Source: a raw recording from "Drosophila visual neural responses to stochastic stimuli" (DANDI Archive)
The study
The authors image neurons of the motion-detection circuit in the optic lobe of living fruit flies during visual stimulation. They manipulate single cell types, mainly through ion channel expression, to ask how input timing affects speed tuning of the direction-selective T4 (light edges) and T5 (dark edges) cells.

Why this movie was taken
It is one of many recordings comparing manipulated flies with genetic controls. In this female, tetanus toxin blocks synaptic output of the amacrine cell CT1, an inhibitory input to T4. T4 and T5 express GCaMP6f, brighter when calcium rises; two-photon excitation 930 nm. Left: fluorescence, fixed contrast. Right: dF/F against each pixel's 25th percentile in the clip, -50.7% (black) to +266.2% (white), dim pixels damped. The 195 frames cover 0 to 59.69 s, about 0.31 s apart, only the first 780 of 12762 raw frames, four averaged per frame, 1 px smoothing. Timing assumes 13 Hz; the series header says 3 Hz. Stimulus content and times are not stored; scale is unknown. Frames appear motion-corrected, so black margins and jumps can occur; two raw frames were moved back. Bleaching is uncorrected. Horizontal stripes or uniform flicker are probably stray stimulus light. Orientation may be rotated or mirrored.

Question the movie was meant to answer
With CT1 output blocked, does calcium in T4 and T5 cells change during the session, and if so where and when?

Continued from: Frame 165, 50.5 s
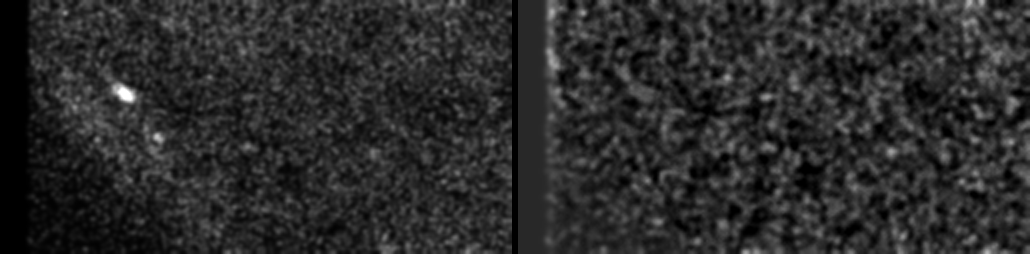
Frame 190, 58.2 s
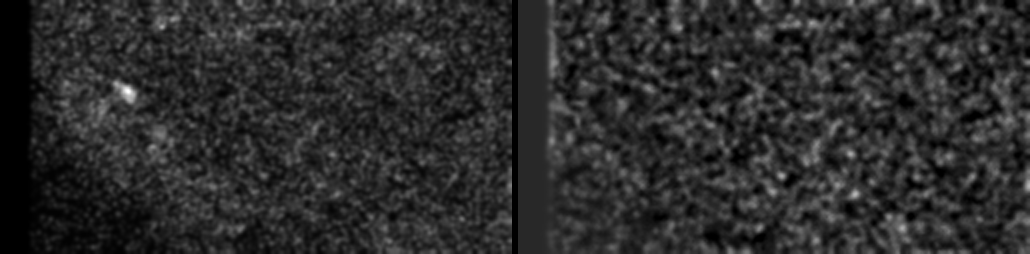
The T4/T5 processes near the tissue edge stay at rest, which extends their quiet period to about 25 s, while a small patch of the most distant deep neuropil briefly brightens. From 55.7 to 56.3 s a compact cluster there is clearly elevated in dF/F, with a matching rise in GCaMP6f, in the same place as the cluster seen at 25.8 s. It is larger than the earlier pinpoints and lasts three frames, so single-pixel noise is a poor explanation; it is absent at 55.4 s, weak at 56.6 s and gone by 56.9 s. A few neurites could have depolarised and cleared their calcium within about a second.

Movement is at least as likely, because at 55.7 s the compact structure and the small process both gain dF/F spots together, and the compact structure is dimmer just before and after the event. A neurite could have slipped briefly into view, although the cluster outlasts those spots. The faint elevation near this place from 49.2 s is lost in speckle by about 52 s, so it was not building toward this event.

By 58.2 s the compact structure and the small process are dimmer and blurred, probably from a focus change. The stray light stays at its minimum until about 58 s, so the stimulus is probably dark. During the previous dark phase the deeper edge group was weakly active; now it is not.

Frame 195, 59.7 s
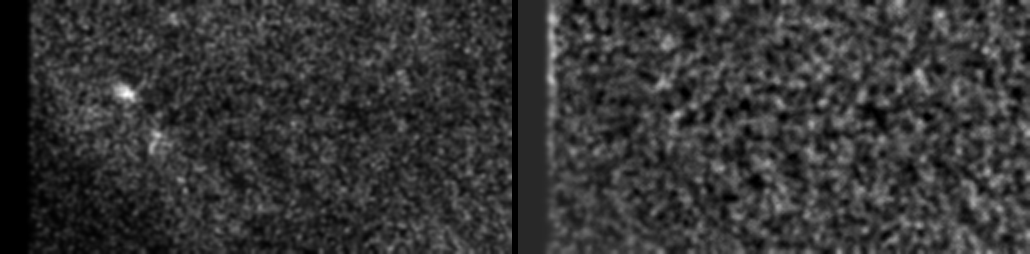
The deep T4/T5 neurites that were active from about 10 to 16 s brighten once more for under a second, either from a brief calcium rise or because they move into focus. At 58.5 s their patch is raised in both GCaMP6f and dF/F, along with a thin oblique process elsewhere in the deep neuropil. By 58.8 s the oblique process is gone and the patch shows its short curved neurite. Only weak spots are left at 59.1 s, and the patch is lost in speckle by 59.7 s.

The onset favours movement, because the compact structure and the small process sharpen in the same frame, and the same neurite appeared for a single frame at 44.0 s. The decay fits calcium clearance somewhat better, since both landmarks stay visible while the patch fades, though different depths could lose focus separately. The stray light also starts its third rise at about 58.2 s, outside the tissue as well, so a visual drive is possible; it accounts for the general dF/F increase by 59.7 s.

The groups near the tissue edge remain at rest, now for about 26 s. Over this clip, T4/T5 cells apparently respond and recover with CT1 output blocked, if the block is complete; altered timing cannot be judged without stimulus times and matched controls.

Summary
T4 and T5 compare light-edge and dark-edge signals from neighbouring points in the eye and send direction-selective output to the lobula plate. From other work, CT1 contacts both on the non-preferred side of their dendrites [PMC7069908]; here tetanus toxin should stop its release. GCaMP6f shows local calcium rises separated by rest. Processes near the tissue edge rise together at 8.3 to 8.6 s and recover by about 10.5 s. A smaller deep group brightens from 9.5 to about 16.3 s, with gaps that suggest movement, and another deep strand from about 16.0 to 17.2 s. The edge region responds again from about 16.6 s, as two groups. The one nearer the edge recovers by about 23 s; the deeper one declines to a low level at 25 s, rises weakly again and stays raised until about 32.6 s, reaching baseline by 33.2 s. The edge groups then stay quiet to 59.7 s, while brief deep signals at 25.8, 44.0, 55.7 and 58.5 s may be movement.
The whole field, outside the tissue too, brightens from about 9 to 14 s, darkens from 21 to 25 s, and repeats this from 33 and 45 s. This is probably stray stimulus light; it is not calcium.

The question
The movie answers partly. Calcium does change with CT1 output blocked, if the block is complete. The clearest changes are in neuropil near the tissue edge, at 8.3 to 10.5 s and from 16.6 s to about 23 s, continuing in the deeper group alone to about 32.6 s. They remain after the common light is subtracted, and the neighbouring compact structure shows no matching rise. Deep changes, such as the cluster at 12.0 s, are less certain because movement in depth could produce them. The movie cannot separate T4 from T5 or show what CT1 loss changes. Stray light gives only rough stimulus timing; durations also depend on the assumed 13 Hz.

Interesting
1. The first edge response begins near the start of brightening, but the larger one falls on steady light and its tail in darkness. In the first minute of two control flies responses cluster around the light changes, with little between; of two other CT1-blocked flies, one also shows some activity between them. Lost inhibition could prolong responses, but so could a different view of the stimulus. The timing is fairly certain, the cause unknown. Repeating identical edges in more CT1-blocked and control flies, matched by layer, would test this.

2. The compact structure stays bright while its neighbours rise and fall. It could be a neurite with high resting calcium, dense GCaMP6f, a damaged process or autofluorescence. Its persistence is certain, its identity a guess. A calcium-insensitive red marker, a z-stack and flies without GCaMP would separate these.

3. The edge groups are silent through the second brightening and darkening, when control flies respond, and so do the other CT1-blocked flies as the light rises. The edge may have moved in a direction these neurites do not prefer, the cells may have adapted, or behavioural state may have changed; bleaching or focus could hide weak signals. The absence of large responses is fairly sure, the cause is not. Aligning stimulus logs, tracking behaviour and presenting a probe edge during silence would help.

